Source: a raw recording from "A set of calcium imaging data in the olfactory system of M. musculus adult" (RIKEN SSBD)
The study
Two-photon GCaMP imaging in living adult mice follows the olfactory pathway from sensory neurons to mitral/tufted cells of the olfactory bulb, comparing activity during nasal airflow and during odors at several dilutions.

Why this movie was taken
It is one of a series pairing benzaldehyde or valeraldehyde with periodic or continuous airflow; here, benzaldehyde 1:100 with continuous airflow in place of sniff pulses (odor and airflow inferred from file labels; the odor itself may be pulsed). The signal is from mitral/tufted cells, inferred to be dendrites in glomeruli; GCaMP variant not recorded. Both panels show the same 509 x 24 µm strip, 0.66 µm per pixel. Top: fluorescence (gray, fixed contrast, gamma 0.8, lightly smoothed). Bottom: dF/F against the mean of 47-52 s (4 µm blur, detector offset not subtracted): black no change, red +30%, yellow +80%, white +150% or more, blue -25%, cyan -50%. 207 frames, 0.106 s apart, each the mean of 3 scans, cover 47.0-68.8 s of a 76 s recording. Stimulus times are not recorded; onset near 54 s is inferred from other trials' signals. There is no breathing trace and no motion or bleaching correction, so tissue shifts can mimic dF/F changes. The recording was not chosen for what it shows.

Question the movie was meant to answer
Does mitral/tufted fluorescence change around the inferred odor time under continuous airflow, and if so where, when and in which direction?

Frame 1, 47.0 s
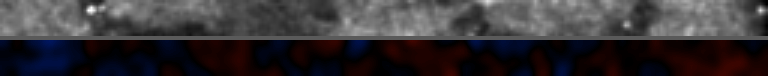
The mitral and tufted cells of the olfactory bulb each send a tufted dendrite into a glomerulus, where axons of sensory neurons carrying the same odorant receptor release glutamate onto it. Depolarization and spiking let calcium into these dendrites and brighten GCaMP, while periglomerular and short-axon cells, through GABA and dopamine, can curb both the sensory terminals and the dendrites. A glomerulus can therefore respond to an odor by rising, falling or staying flat. Other work shows that many sensory neurons also respond to airflow pressure, so each sniff normally imposes a rhythm on this input. Here steady airflow replaces the pulses, to test what benzaldehyde evokes without that imposed rhythm.

The dendrites now appear to be in their pre-odor state. Several broad, finely mottled stretches of moderate GCaMP signal, probably glomerular neuropil, are separated by dim gaps that may be vessels or unlabelled cells around the glomeruli. The few compact bright spots could be cell bodies, dendrites seen end-on or autofluorescent debris. Departures from baseline are weak, of both signs and patchy, with no glomerulus-sized stretch strongly active. Because this frame lies within the baseline period, that shows only ordinary fluctuation and noise, and cannot reveal whether airflow is already holding tonic activity up.

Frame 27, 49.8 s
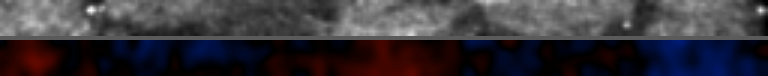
Before the inferred odor time, the mitral and tufted dendrites already fluctuate, and some of these changes have the scale of single glomeruli. One central stretch of neuropil, roughly 70-80 µm wide between two dim gaps, lies about 7% below its baseline mean at 48.4-48.5 s. By 48.8 s it averages about +10%, and by 49.0 s it is back at baseline, before a weaker rise to about +6% from 49.5 s. A fast rise and fall like this fits a brief spontaneous burst of dendritic calcium entry, probably shared by sister cells through common sensory input and dendritic coupling.

The other stretches do not follow it: the far-left one moves through its own lows at 48.5 and 48.8 s and small rises at 49.1 and 49.8 s, and the far-right one dips at 49.8 s. That independence, with bright landmarks holding position, argues against a uniform sideways shift, although local or depth motion remains possible. Residual breathing, airflow-driven input or intrinsic bursting could each drive the fluctuations. A later odor response must exceed or outlast them.

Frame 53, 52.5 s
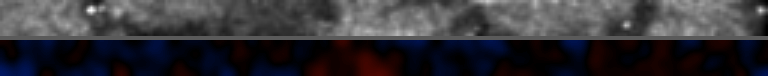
The mitral and tufted dendrites remain in spontaneous, pre-odor activity, but their fluctuations are sometimes shared. At 50.2 s several stretches between the far-left and the right are raised together, though only by about 2-6%, and by 50.7 s this has gone. The clearest event comes at 51.2-51.3 s, when the stretch right of centre and then the far-right one rise to about +6-8% while the far-left one sits about 6% low. That tempers the earlier emphasis on independence: a common input, such as residual respiratory or airflow drive to many sensory neurons, could briefly lift neighbouring glomeruli, though a small depth shift could do the same.

The coupling does not last. By 51.6 s the right side is below baseline, and the far-left stretch has turned slightly positive. Lateral inhibition could set left against right, but a few weak coincidences are poor evidence, and tilt of the tissue could mimic it. By 52.5 s only part of the central stretch is faintly raised. No glomerulus-sized stretch holds a large change, so nothing yet resembles an odor response.

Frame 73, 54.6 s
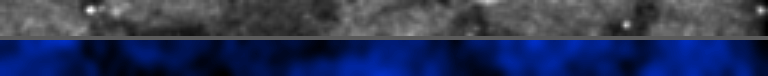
Around the inferred odor time, the mitral and tufted dendrites go from patchy fluctuations to a shared fall. The central stretch drops from slightly raised to about 10% below baseline between 52.5 and 52.8 s, then recovers. At 53.9 s the stretch just right of the far-left one brightens by roughly 6% while those on the right dip by 5-8%. By 54.3 s the far-left one is slightly raised and the right side is back near baseline. At 54.6 s all the neuropil falls together, to about -6% beside the far-left stretch and -11 to -14% in the others, while the dim gaps change less.

No earlier moment lowered every stretch at once, which makes an ordinary spontaneous trough unlikely. A repeat of this trial falls in the same way at the same time, so the dip is probably locked to the stimulus. If calcium really fell, tonic dendritic activity was reduced, perhaps because airflow was briefly interrupted as the stream switched to odor, or by fast widespread inhibition through periglomerular and short-axon cells. Nasal airflow is known to support basal glomerular activity [PMC13116878]. The bright landmarks hold position, which argues against a sideways shift, though depth motion remains possible.

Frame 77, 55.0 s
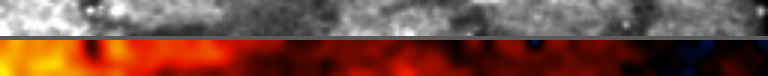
The mitral and tufted dendrites now switch from the shared trough to strong, staggered excitation, the first change here that looks like an odor response. The trough first deepens to about -20% in the central and right stretches by 54.8 s, while the far-left stretch and its neighbour begin to recover. By 54.9 s these two average roughly +20%; at 55.0 s they reach about +60% and +37%. The central stretch, still falling when they turned, follows about one frame later to roughly +16%, with the one right of centre at +11%, and the far-right one only regains baseline.

Probably benzaldehyde-sensitive sensory axons drive the left glomeruli hardest, with tufted-cell and dendritic coupling amplifying calcium entry. The fall preceded any visible excitation, so these glomeruli did not start it; inhibition from elsewhere or a pause in airflow could have. It lasts only about 0.3 s. In valeraldehyde trials of this series a similar dip again comes just before excitation, although its time differs between trials, which ties it to stimulus onset rather than to slow drift. Two compact spots on the right dim slightly, so depth motion may contribute there, but it poorly explains the large left-sided rise.

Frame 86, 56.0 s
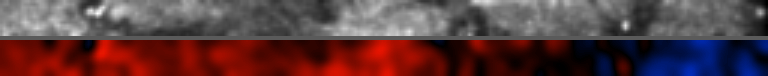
The mitral and tufted dendrites now respond in bursts rather than on a plateau. The first burst peaks near 55.15 s at about +73% in the far-left stretch and +43% in its neighbour. By 55.25 s the central stretch has climbed to about +43%, the one right of centre to about +22%, and even the far-right one to roughly +18%. All fall steeply by 55.5 s, then a second burst peaks at 55.7-55.8 s with about +60% in the far-left stretch, +36% in its neighbour and +48% in the centre. The left fades first, with both left stretches at about +15% by 56.0 s.

The bursts are about 0.6 s apart. A repeat of this trial peaks within about 0.1 s of the same times, as free-running breathing or intrinsic tufted-cell bursting would hardly do, so pulsed odor, or airflow gated by the apparatus, probably sets the rhythm despite the steady-flow label.

The far-right stretch barely joins the second burst and falls to about -9% at 56.0 s, perhaps through lateral inhibition or loss of tonic input. The compact spots beside the far-left stretch change shape as the tissue starts to drift, by about 1 µm so far, so motion may contribute to that dip.

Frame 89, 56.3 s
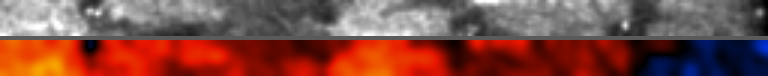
The mitral and tufted dendrites fire a third burst, and its order repeats that of the first. Calcium first drains almost fully: at 56.1 s the far-left and central stretches are within about 10% of baseline, and the stretch right of centre dips just below. The far-left stretch then jumps to roughly +29% at 56.2 s and +47% at 56.3 s, while the central one climbs from about +17% to +36%.

The recurring left lead suggests that each glomerulus has its own latency, probably set by how strongly benzaldehyde drives its sensory axons. Far-left peaks about 0.6 s apart now form a regular series. The repeat trial keeps the same timing, so externally timed odor pulses remain the likelier gate than residual breathing.

The far-right stretch stays about 5-10% below baseline through the lull and the rise of the burst. Having risen with the first burst, it may now be under accumulating lateral inhibition or be losing tonic sensory drive. The bright landmarks have moved slowly by one to two micrometres, so drift across finely textured neuropil could contribute to so small a fall.

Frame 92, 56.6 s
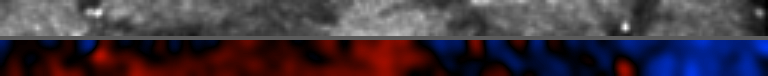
The mitral and tufted dendrites let the third burst lapse, and the glomeruli leave it in the order they entered. The far-left stretch is already fading at 56.4 s, when the central one holds at about +37%. By 56.5 s the left is at +18% and the centre at +26%; by 56.6 s they are at about +3% and +10%. The far-left stretch's rise and collapse within roughly 0.5 s suggest that sensory drive came as a short pulse, with periglomerular feedback probably helping to end it. The central glomerulus lags at both ends, as expected from later or longer input.

The far-right stretch reaches baseline at 56.4 s, then falls to about -13%, as the stretch right of centre dips slightly. Its dendrites probably share the rhythm weakly on a lowered floor, consistent with inhibition or reduced tonic drive. One compact spot beside it brightens while the tissue continues its slow drift, so motion may contribute at this margin.

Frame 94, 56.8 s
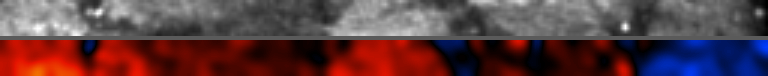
The mitral and tufted dendrites start a fourth burst about 0.6 s after the onset of the third, so the rhythm is holding. At 56.7 s the central stretch is still draining, to about +3%, while the far-left one has begun to turn up weakly. One frame later the far-left stretch reaches roughly +28%, its neighbour about +15%, and the centre about +19%. The left lead persists but is slight, with most of the rise falling in the same 0.1 s. Such a regular, shared restart argues against independent bursting in each glomerulus. The spacing matches the artificial-sniff interval of this series' periodic trials, which favours a gate set by the apparatus, such as odor pulses, over residual breathing.

The stretch right of centre moves from slightly below baseline to about +5%, sharing the drive weakly. The far-right one bottoms near -17% at 56.7 s and lifts only to about -12%. Its selective depression favours lateral inhibition or lost tonic input. The tissue has drifted about 2 µm by now, so a contribution from motion remains possible, but valeraldehyde trials drift at least as far while this stretch stays raised.

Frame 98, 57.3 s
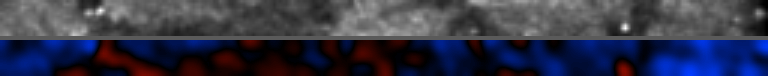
The mitral and tufted dendrites complete a fourth burst, again with the left glomerulus letting go first. The far-left stretch peaks at about +28% and the centre at about +31% near 56.9-57.0 s, roughly 0.6 s after the third peak. By 57.05 s the far-left one has fallen to about +13% while the centre holds +29%, and by 57.3 s the centre is back near baseline and the left about 8% below it. The central peak is slightly below that of the third burst, whereas the left one has dropped from about +47%, perhaps through sensory adaptation or presynaptic inhibition of its sensory terminals.

This trough is deeper than the last, so inhibition or lost tonic drive may now outlast each burst. The far-right stretch lifts briefly to about -6% before sinking back to about -15%, keeping the rhythm on its lowered floor. The paired spots beside the far-left stretch have gradually changed shape as the tissue drifts; that drift is slow and does not follow the bursts, so it poorly explains the speed of this fall.

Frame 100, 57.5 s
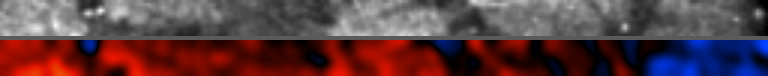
The mitral and tufted dendrites start a fifth burst about 0.6 s after the onset of the fourth, so the trough at 57.3 s was a pause between inputs. At 57.4 s the far-left stretch has only climbed back to near baseline, while its neighbour, never depressed in that trough, is at about +6%. One frame later the far-left stretch reaches about +21%, and its neighbour and the centre about +16%. The centre thus joins within the same 0.1 s, as expected from a shared drive.

The stretch right of centre turns weakly positive, and the far-right one lifts only from about -15% to -11%. Selective inhibition or lost tonic drive still fits.

The compact spots on the right vary from frame to frame without keeping to the burst phase, while the tissue as a whole drifts slowly. Motion therefore colours the smaller, fine-grained changes, but does not supply the rhythm.

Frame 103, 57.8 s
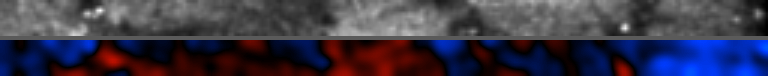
The mitral and tufted dendrites complete a smaller fifth burst, and the glomeruli again drop out in sequence. The far-left stretch peaks at about +22% at 57.5-57.6 s, whereas the centre reaches roughly +27% at 57.6 s, about 0.6 s after its fourth peak. The left then falls to about +8% at 57.7 s and -6% at 57.8 s, while the centre still holds about +23% and then +8%.

Left peaks have declined from about +47% to +22% over three bursts, and central ones from about +37% to +27%. Much of the left decline is a sinking floor: its troughs before these bursts fall from about +8% to -8%, while the rise within each burst goes from about 39 points to 25 and then 30. This unequal loss argues against simple bleaching. It suggests that a slow, tonic part of the response decays through adaptation of the left axons, presynaptic inhibition or lost background drive, while each new pulse still adds calcium.

The stretch right of centre rises weakly to about +10%, then dips, while the far-right one lifts little before sinking to about -19%.

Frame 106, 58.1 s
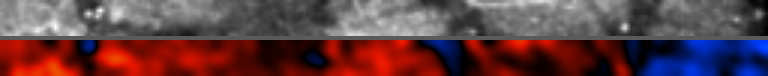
The mitral and tufted dendrites fire a sixth burst, about 0.6 s after the fifth began. At 57.9 s the far-left stretch lies about 11% below baseline and the centre has drained nearly to baseline. At 58.0 s both left stretches are rising, the neighbour standing higher at about +10% because it starts from a higher floor. By 58.1 s both reach roughly +21%, the centre about +18%, and the stretch right of centre about +9%, close to its fifth-burst level.

The far-left stretch only equals its fifth peak, but climbs about 30 points from a lower trough, as it did then. The fast, pulse-locked input therefore seems to have steadied after the large early bursts, while the lowered floor persists. That fits early adaptation of a slow component better than progressive failure of the sensory axons.

The far-right stretch lifts only slightly, to about -12%, so its dendrites probably remain inhibited or short of tonic drive.

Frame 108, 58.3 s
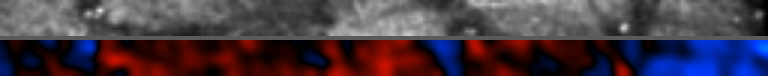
The mitral and tufted dendrites let the sixth burst go, and the far-left glomerulus again releases first. It slips from about +21% to +13% in one frame and to baseline, with patches slightly below, by 58.3 s. Over the same time the centre edges up to about +22% and still holds +10%. The far-left stretch's neighbour also keeps about +18% and then +9%. Its higher floor and slower release suggest that these two adjacent stretches are separate glomeruli, although they rise and peak almost together.

The stretch right of centre peaks a frame later at about +14%, then fades to about +4%, consistent with weak, brief drive. The far-right one stays at about -12% even at the height of this burst and sinks to -15%, so its depression is not simply the trough of the shared rhythm.

The far-left's loss within about 0.2 s is quick for many GCaMPs, so suppression below resting activity may add to the end of the pulse.

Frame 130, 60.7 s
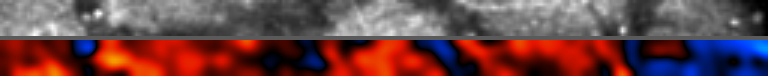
The mitral and tufted dendrites keep bursting on the same clock: further peaks come near 58.7, 59.3 and 59.9 s, still 0.6 s apart, and another is under way at 60.7 s. Between them the far-left stretch falls to about -13 to -15% and the centre to about -5 to -8%. The far-left glomerulus peaks at only +13 to +17%, far below its first +73%, yet each pulse still lifts it by roughly 25-30 points. Its slow response has thus decayed, while pulse-locked input has not. The repeat trial keeps this timing too, which favours externally timed odor pulses.

The weaker partners gain ground. The stretch right of centre climbs from about +9% at 58.7 s to +16% at 59.9 s and +18% at 60.7 s, and the far-left's neighbour from about +17% to +27%. Repeated input may recruit them, or inhibition may relax. Facilitating and adapting glomeruli are known to occur side by side at the level of glutamate input [PMC8059884].

The far-right stretch stays at about -8 to -20% until 60.4 s, then rises to -7% by 60.7 s. Fine patches of fixed sign and a newly bright compact spot there appear as the tissue drifts, by now almost 5 µm, and so probably reflect motion.

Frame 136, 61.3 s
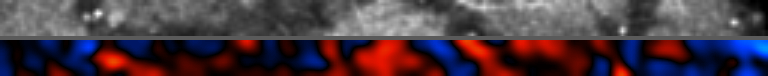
The mitral and tufted dendrites let this wider and longer burst decay as a staggered release running from the left glomeruli toward the right. The far-left stretch has stayed near +15% for about 0.4 s, longer than in the preceding bursts, and then drops from about +14% to baseline between 61.0 and 61.2 s. Its neighbour drains more steadily, from about +28% to +5%. The centre peaks at about +29% near 60.75 s and still holds +13% at 61.3 s. The stretch right of centre keeps about +17-21% until 61.1 s before it weakens to about +8%, so the glomerulus recruited last now outlasts the left ones.

The left's final fall is as quick as in earlier bursts, so it is the drive that lasted longer: probably the last pulse was prolonged, or uninterrupted airflow returned. The repeat trial also ends with a broad, late burst.

The far-right stretch recovers with it, from about -17% at 60.3 s to baseline at 60.75 s, and then stays within a few percent of baseline instead of sinking into a new trough. Its depression was therefore largely reversible, as expected of suppressed activity rather than bleaching. A small patch in the left's neighbour stays bright as surrounding neuropil empties, probably because drift has brought a brighter structure there.

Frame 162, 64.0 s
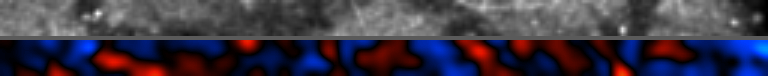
The mitral and tufted dendrites stop bursting and settle near baseline, so the strong excitation that began around 55 s is over. The centre drops from about +13% to baseline by 61.7 s, and the stretch right of centre weakens with it. Through 64.0 s only small fluctuations remain, with the far-left stretch about 5% low on average and reaching -9 to -11% at 62.2 and 62.8 s. No 0.6 s rhythm is left in it. Probably odor delivery ended and its pulsing with it; breathing that merely gated odor could continue unseen.

The far-right stretch stays recovered, averaging about -2 to -3%, whereas it lay 8-20% low in most of the later bursting. Its suppression therefore ended with the bursts, which supports an odor-linked loss of activity, either through lateral inhibition or through reduced sensory drive. In other work suppressed mitral/tufted calcium was nearly always matched by reduced glutamate input [PMC8059884], so reduced input deserves at least equal weight.

What else remains is a nearly fixed mosaic of rises and falls, side by side within the same stretches, with the strongest loss at the far-right outer margin. It built up during the bursts as the tissue drifted by about 5 µm, and it stopped changing when the drift did, so it is motion rather than lasting activity.

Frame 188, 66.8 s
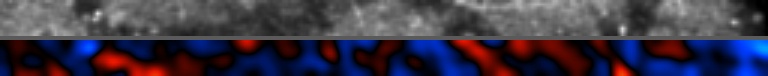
The mitral and tufted dendrites stay in their post-response resting state, with no return of bursting and no rebound. The far-left glomerulus fluctuates most: it lies near baseline at 64.0-64.5 s, falls to about -10% at 64.8-65.0 s, recovers, falls again to about -10% at 66.4 s and is near baseline at 66.7-66.8 s. The centre and the stretch right of centre do not follow it consistently, so a shared drive is not evident. These swings are no larger than the pre-odor ones, and probably reflect spontaneous or airflow-driven input reaching single glomeruli without effective odor, though slight depth motion could do the same.

The mosaic of rises and falls keeps its pattern throughout, including the loss at the far-right outer margin, while the main far-right stretch averages only about -2%. Dendritic calcium would be unlikely to stay so fixed for seconds within single glomeruli, as expected if the tissue has settled in a new position. With each stretch still averaging within about 5% of baseline, bleaching or lasting suppression across all glomeruli is small.

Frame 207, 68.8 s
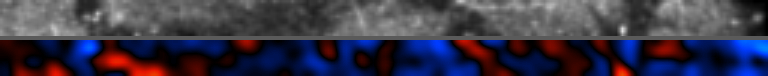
The mitral and tufted dendrites stay at rest to the end of the movie, with only a weak residual fluctuation, clearest in the far-left glomerulus. It falls to roughly -10% at 67.4-67.5 s, recovers near baseline by 67.7 s, falls again to about -8% at 68.2 s and is slightly positive at 68.5 s. The stretch right of centre and the far-right one also lift to about +5-7% at 68.5 s, but one coincidence is weak evidence for a common respiratory or airflow drive, and slight depth motion could do the same. Without effective odor no burst follows.

The mosaic again stays fixed, as expected after a lasting tissue shift. The far-right stretch now averages at baseline, with loss confined to its outer margin. Its earlier fall during the bursts was therefore reversible, which leaves odor-linked suppression the best explanation there. The clearest response in the movie remains the staggered, rhythmic excitation of the left and central glomeruli from about 55 to 61 s.

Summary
Mitral and tufted cells receive odor input through dendrites in glomeruli, where sensory axons excite them and periglomerular and short-axon cells can restrain them. From 47 to about 54.5 s, dendritic GCaMP fluctuated by up to about 10% per stretch, mostly independently, without sustained change. At 54.6-54.8 s all the neuropil dipped, to about -20% in the central and right stretches. Excitation began at 54.9 s: the far-left stretch reached about +73% at 55.15 s and the centre +43% at 55.25 s. Ten bursts followed, nine of them 0.6 s apart through 59.9 s and a longer last one at 60.7 s, the left leading and usually releasing first. The far-left peaks fell to about +15% because the floor sank, while each later pulse still added 25-30 points. The stretch right of centre weakened and then regained strength. The far-right stretch, after joining the first burst, ran at about -10 to -20% between bursts and recovered during the last one. By 61.7 s bursting had stopped. A fixed mosaic of rises and falls remained, from a slow tissue drift of about 5 µm. Externally timed odor pulses, shaped by adaptation and glomerulus-specific suppression, are the likeliest explanation.

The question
Yes for the change, only partly for its cause. The left and central glomeruli rise in bursts from 54.9 to about 61 s, well above the pre-odor fluctuations and too strongly and sequentially for motion. The stretch right of centre joins more weakly. The far-right one rises briefly, then falls from about 56 to 60.5 s and returns to baseline; only its outer margin stays low, as expected from drift. The brief fall at 54.6-54.8 s is real in the signal. A repeat of this trial reproduces the dip, the burst times, the left decline and the far-right fall and recovery. Valeraldehyde trials with similar drift instead raise the far-right stretch, so the pattern depends on the odor. Without stimulus times, a breathing trace or an odor-free trial, the separate roles of benzaldehyde, airflow switching and breathing remain unproven.

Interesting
1. Bursts recur at about 1.66 Hz despite continuous airflow, with no clear rhythm before or after. The timing repeats within about 0.1 s in a second trial and matches the 0.6 s artificial sniff of the periodic trials, so pulsed odor or apparatus-gated flow is more likely than breathing. The initial dip could then be a brief loss of airflow drive. The rhythm is certain, its source is probable. Record valve times, odor concentration, nasal pressure and breathing.

2. The far-left glomerulus peaks about 0.05 s before the centre in every burst and again in the repeat trial. Different receptor affinities or feedback inhibition could set this timing. Confidence in the lead is fairly high, but its size is below the frame interval. Scan faster, vary concentration, and image sensory terminals together with dendrites.

3. The far-right stretch joins the first burst, then sinks while others fire, and recovers when they stop. This could be lateral inhibition or lost sensory drive; elsewhere, suppressed mitral/tufted calcium was nearly always matched by reduced glutamate input [PMC8059884]. Confidence that it is activity is moderate, because tissue drifted but the fall reversed and is absent with valeraldehyde. Repeat with a calcium-insensitive reference fluorophore and a glutamate sensor, then apply GABA-receptor blockers locally.

